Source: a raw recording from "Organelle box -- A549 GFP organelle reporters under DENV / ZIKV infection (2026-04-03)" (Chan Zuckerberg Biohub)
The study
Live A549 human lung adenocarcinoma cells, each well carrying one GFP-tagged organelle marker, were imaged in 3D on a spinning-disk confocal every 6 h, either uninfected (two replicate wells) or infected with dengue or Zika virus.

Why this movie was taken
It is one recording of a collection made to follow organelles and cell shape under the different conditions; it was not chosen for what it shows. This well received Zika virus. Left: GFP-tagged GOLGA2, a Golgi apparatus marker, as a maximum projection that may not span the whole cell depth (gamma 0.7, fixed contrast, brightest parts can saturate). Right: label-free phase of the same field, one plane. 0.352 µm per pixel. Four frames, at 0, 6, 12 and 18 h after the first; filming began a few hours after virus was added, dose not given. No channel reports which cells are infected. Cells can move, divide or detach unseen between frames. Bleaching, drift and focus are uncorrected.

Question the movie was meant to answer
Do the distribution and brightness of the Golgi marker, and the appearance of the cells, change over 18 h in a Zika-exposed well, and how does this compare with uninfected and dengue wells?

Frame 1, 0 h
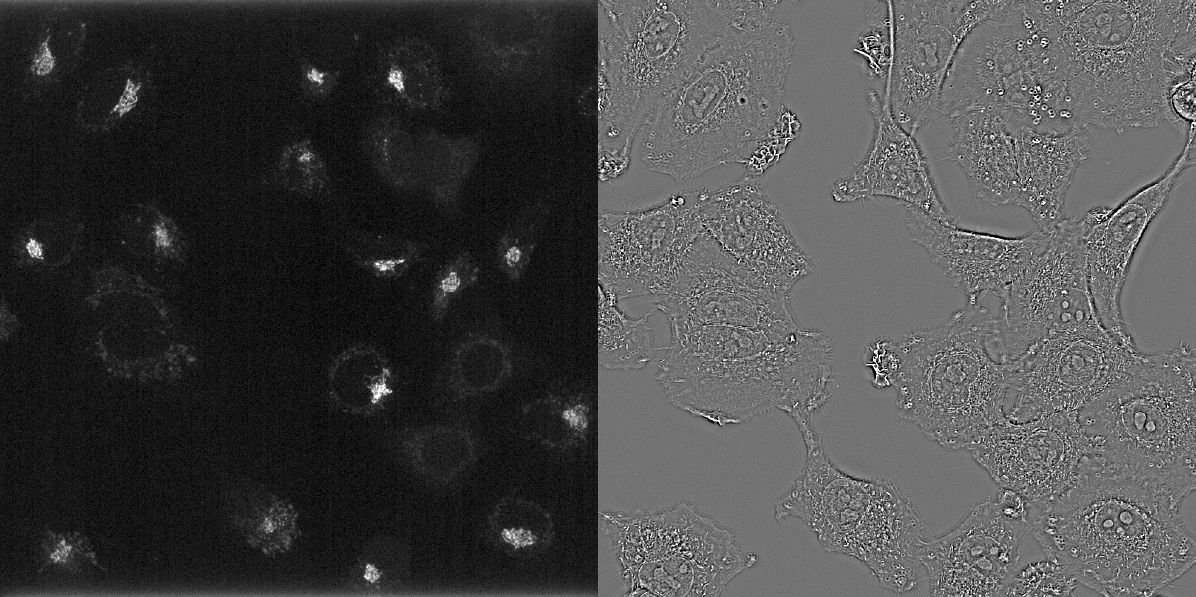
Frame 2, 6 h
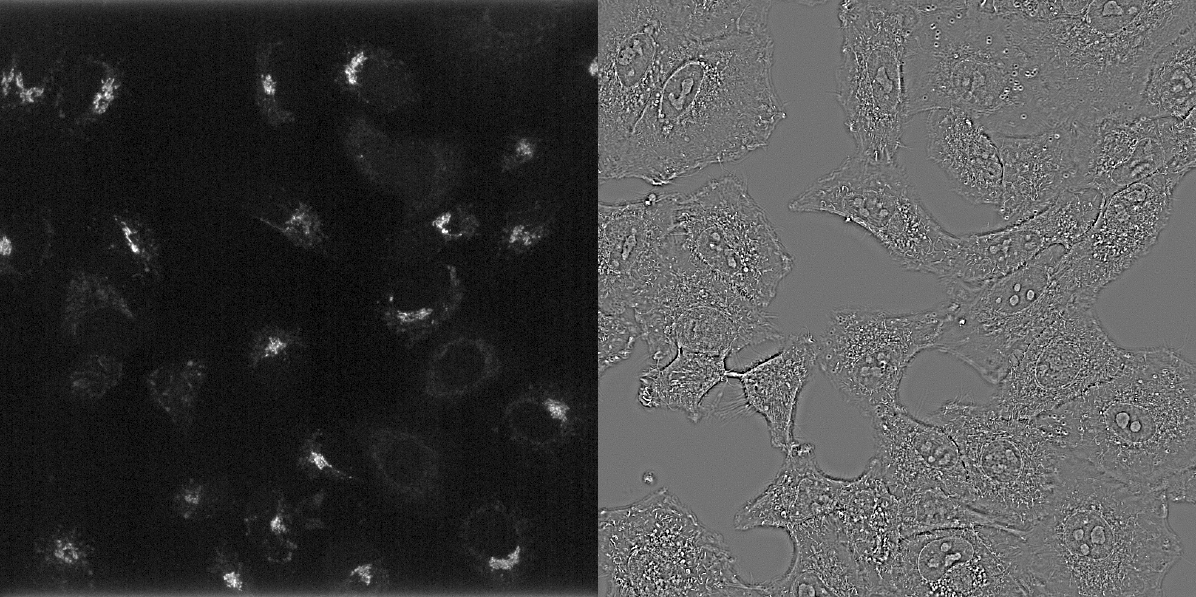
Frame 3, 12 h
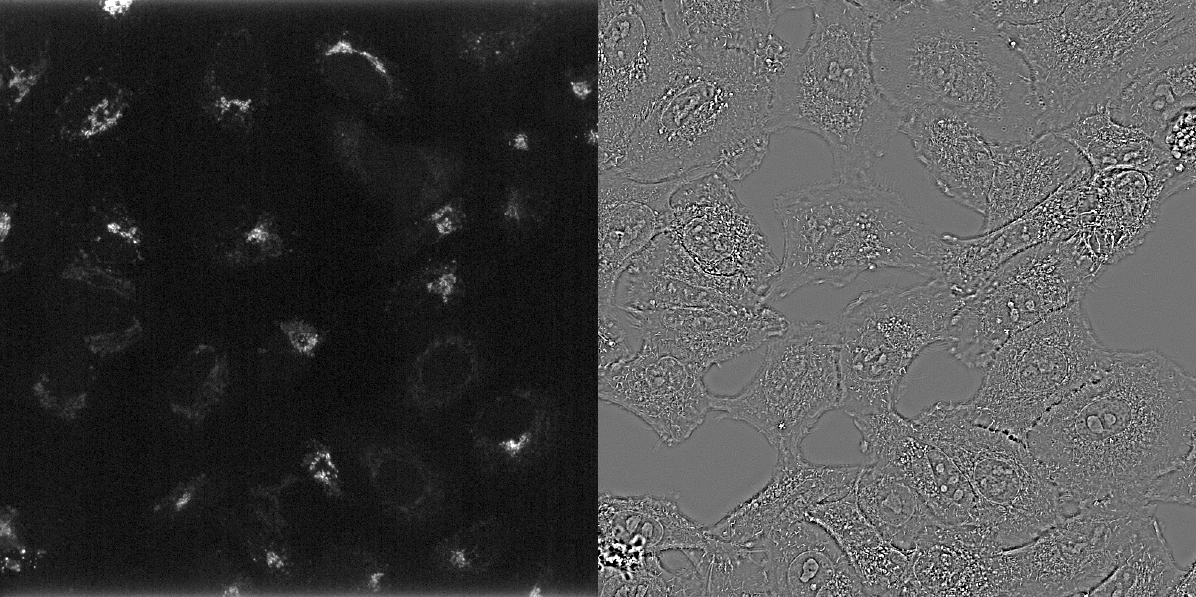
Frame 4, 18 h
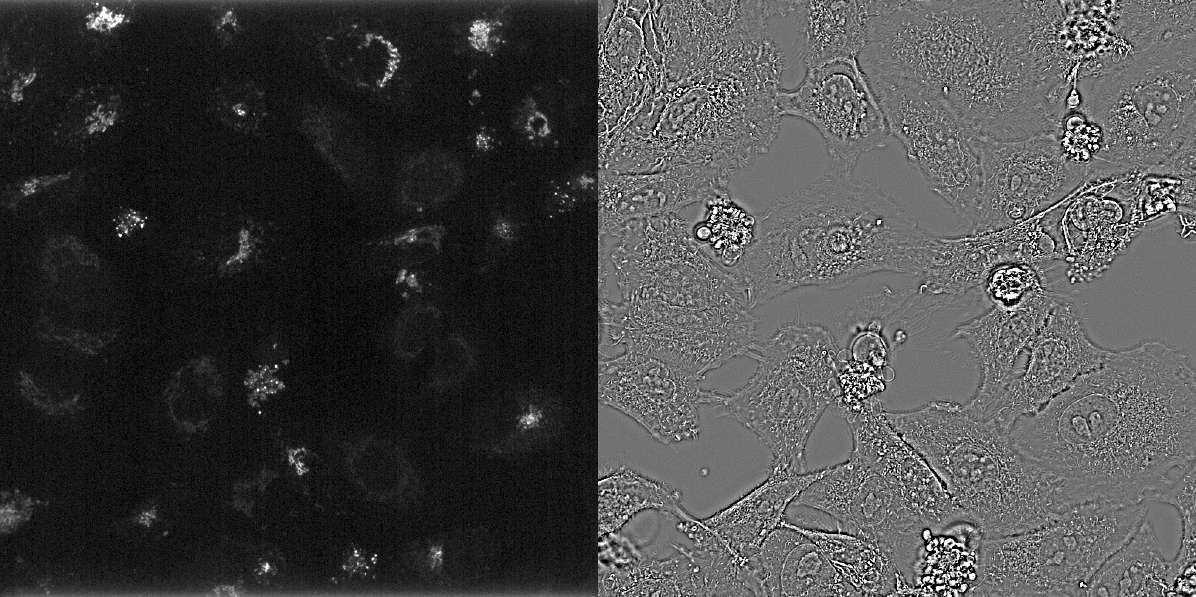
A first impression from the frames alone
Dying cells may break their Golgi in two ways: a few coarse blobs or many fine round puncta. Seen: at 18 h the collapsed cells do not share one Golgi pattern. One compact, smooth-rimmed body on the right keeps GOLGA2 as three or four coarse clumps where a juxtanuclear patch lay at 12 h. The central body and one left of centre hold many small, bright, round puncta scattered through the cell. Known: caspase cleavage of golgins fragments the Golgi, whereas ribbon unlinking or membrane swelling can leave larger pieces. Inference: the patterns could be early and late stages of one death program, or two programs, such as apoptosis and the vacuolating, paraptosis-like death described for Zika in other human cells. Rounding and projection could also merge puncta into apparent clumps.

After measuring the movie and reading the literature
Two Golgi patterns in dying cells, not separable
In one Zika-exposed field, one smooth collapsed body kept its Golgi marker in about three larger clumps while most others held many tiny dots, but counts across 23 sightings do not show two separate kinds, and slight blur could create the difference.

When a cell dies by apoptosis its Golgi ribbon is dismantled, with golgins cut irreversibly (PMC4635215). The first reader saw two outcomes in one Zika-exposed field and asked whether they mark two kinds of death.

The split does not hold up as two kinds. Among 23 body-frames in four movies, coarse GOLGA2 structure occurs in 3 of 6 smooth-rimmed and 2 of 17 blebbed ones (p = 0.09), with the cut placed after seeing the data. A computed outline score, not itself validated, neither matches my by-eye classes (p = 0.35) nor follows fragment width. The coarse body on the right (1.21 µm) has the same structure width as UR2, a tight group of puncta (1.20 µm), and peak counts do not differ between classes (11 vs 12).

What is seen is narrower. At 18 h the right body does hold about three clumps, where left and central hold 10 and 12 separate components. None existed as a collapsed body at 12 h. Average width differs between by-eye classes (1.09 vs 0.77 µm, p = 0.008; 0.04 after dropping two doubtful cases), but the sorting was not blind, repeats remain and bodies in one well are not independent.

The maximum projection could have produced this. It may not span a rounded cell and it merges depths. Smoothing the fine bodies by half a micrometre gives widths covering the coarse body, and broader bodies have dimmer peaks (Spearman -0.42, p = 0.045). Against blur alone, the right body keeps a larger fine-scale fraction (0.27) than any of 17 blurred bodies (0.06-0.18), though noise inflates that number in dim bodies.

Stage is the other ordinary answer, and its order is unknown: one candidate in ZIKV_3 goes from blebbed puncta to smooth and dim, another in ZIKV_1 from smooth to fine puncta. Both identities are inferred across 6 h.

The pattern is not shown to belong to Zika. A dengue body has fine puncta, and in an uninfected field puncta lie beside a blebbed patch. Infection of single cells is unknown.

Vacuolating, caspase-independent death is reported for Zika in myoblasts (PMC7508361), but cause and mechanism are untested here. I commit at about 70% to one death process seen through different optics or stages. What is left as new is only the live GOLGA2 record. 3D stacks every 10-15 min with a caspase reporter would decide.

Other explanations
1. Two death programs (apoptosis vs vacuolating, paraptosis-like): about 7%. For: by-eye rim class goes with width (p = 0.007-0.04), and caspase-independent vacuolating death is reported in Zika-infected myoblasts (PMC7508361). Against: coarse in only 3 of 6 smooth and in 2 of 17 blebbed (p = 0.09), outline score shows no link, widths near-continuous, compaction and not large clear vacuoles in the right body. Untested: caspase, membrane integrity, viral protein.

2. Coarse first, fine later: about 15% (part of the stage share). For: the right body's clumps lie near a 12 h juxtanuclear patch and the ZIKV_1 pair has this order. Against: the ZIKV_3 candidate has the reverse order (1 against 1). Untested at 6 h spacing.

3. Clumps from a living neighbour in the same projection: 10-15% for the right body (part of the optics share). For: projection merges depths; bodies f and k lie on or near flat cells' Golgi. Against: clumps within the right body's outline.

4. Mitotic rounding: under 5%. The 3 mitotic-looking control cells are wide with sparse puncta; the three named bodies are dense or blebbed.

5. A Zika-specific effect: under 10%. One dengue body shows the fine pattern, and puncta lie beside a blebbed patch in one uninfected field.

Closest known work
Nearest: PMC4635215 (opened at passages), a review: the Golgi is dispersed to mini-stacks or completely disassembled depending on the perturbation, and in apoptosis golgins are irreversibly cleaved. Same: partial and complete Golgi break-up in stress and death. Differs: no Zika, no live GOLGA2, no relation to body outline in the passages read. Left as new: only live GOLGA2 images of collapsed A549 cells in Zika and dengue wells; not a two-class result.
PMC7508361 (opened at passages): Zika in human myoblasts, caspase-independent vacuolating death; Golgi appears only as a proteomic term in those passages.
PMC7697661 (opened at passages): Zika activates caspases in neural progenitors, with vacuoles; no Golgi result in the passages.
PMC8581157 (opened at passages): GM130 review, links GM130 loss to apoptosis-related hydrolysis; no fragment sizes.
PMC7925091 (abstract only): hepatitis C virus fragments the Golgi; other virus.
PMC5470047 (Monel 2017): tried, not available; known through citing papers only.

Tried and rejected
Saturation as the cause of the clumps: rejected (0 saturated px in the right body). Mitosis: rejected on outline. Mask solidity did not separate right (0.95) from left (0.96), and a polar outline-roughness score did not separate the by-eye classes (p = 0.35) or follow width. Peak counts did not separate them (11 vs 12, p = 0.75). Spot width misclassifies crowded bright bodies (UR1, n), so autocorrelation was added. Stage order: two candidate sequences disagree. A clean absence in uninfected wells, which my first draft implied from the last frames, was withdrawn after a check. Also withdrawn: the first draft's claim that coarse smooth bodies recur in 3 of 3 Zika fields. Tests that cannot be run here: 3D stacks, finer time steps, caspase, membrane and viral stains. Folders other4 and other9 were visible on disk but not used, because my five movie opens were spent. Two last searches (Zika death in A549; organelles in blebbing cells) were refused at the limit, so the literature check is incomplete there.

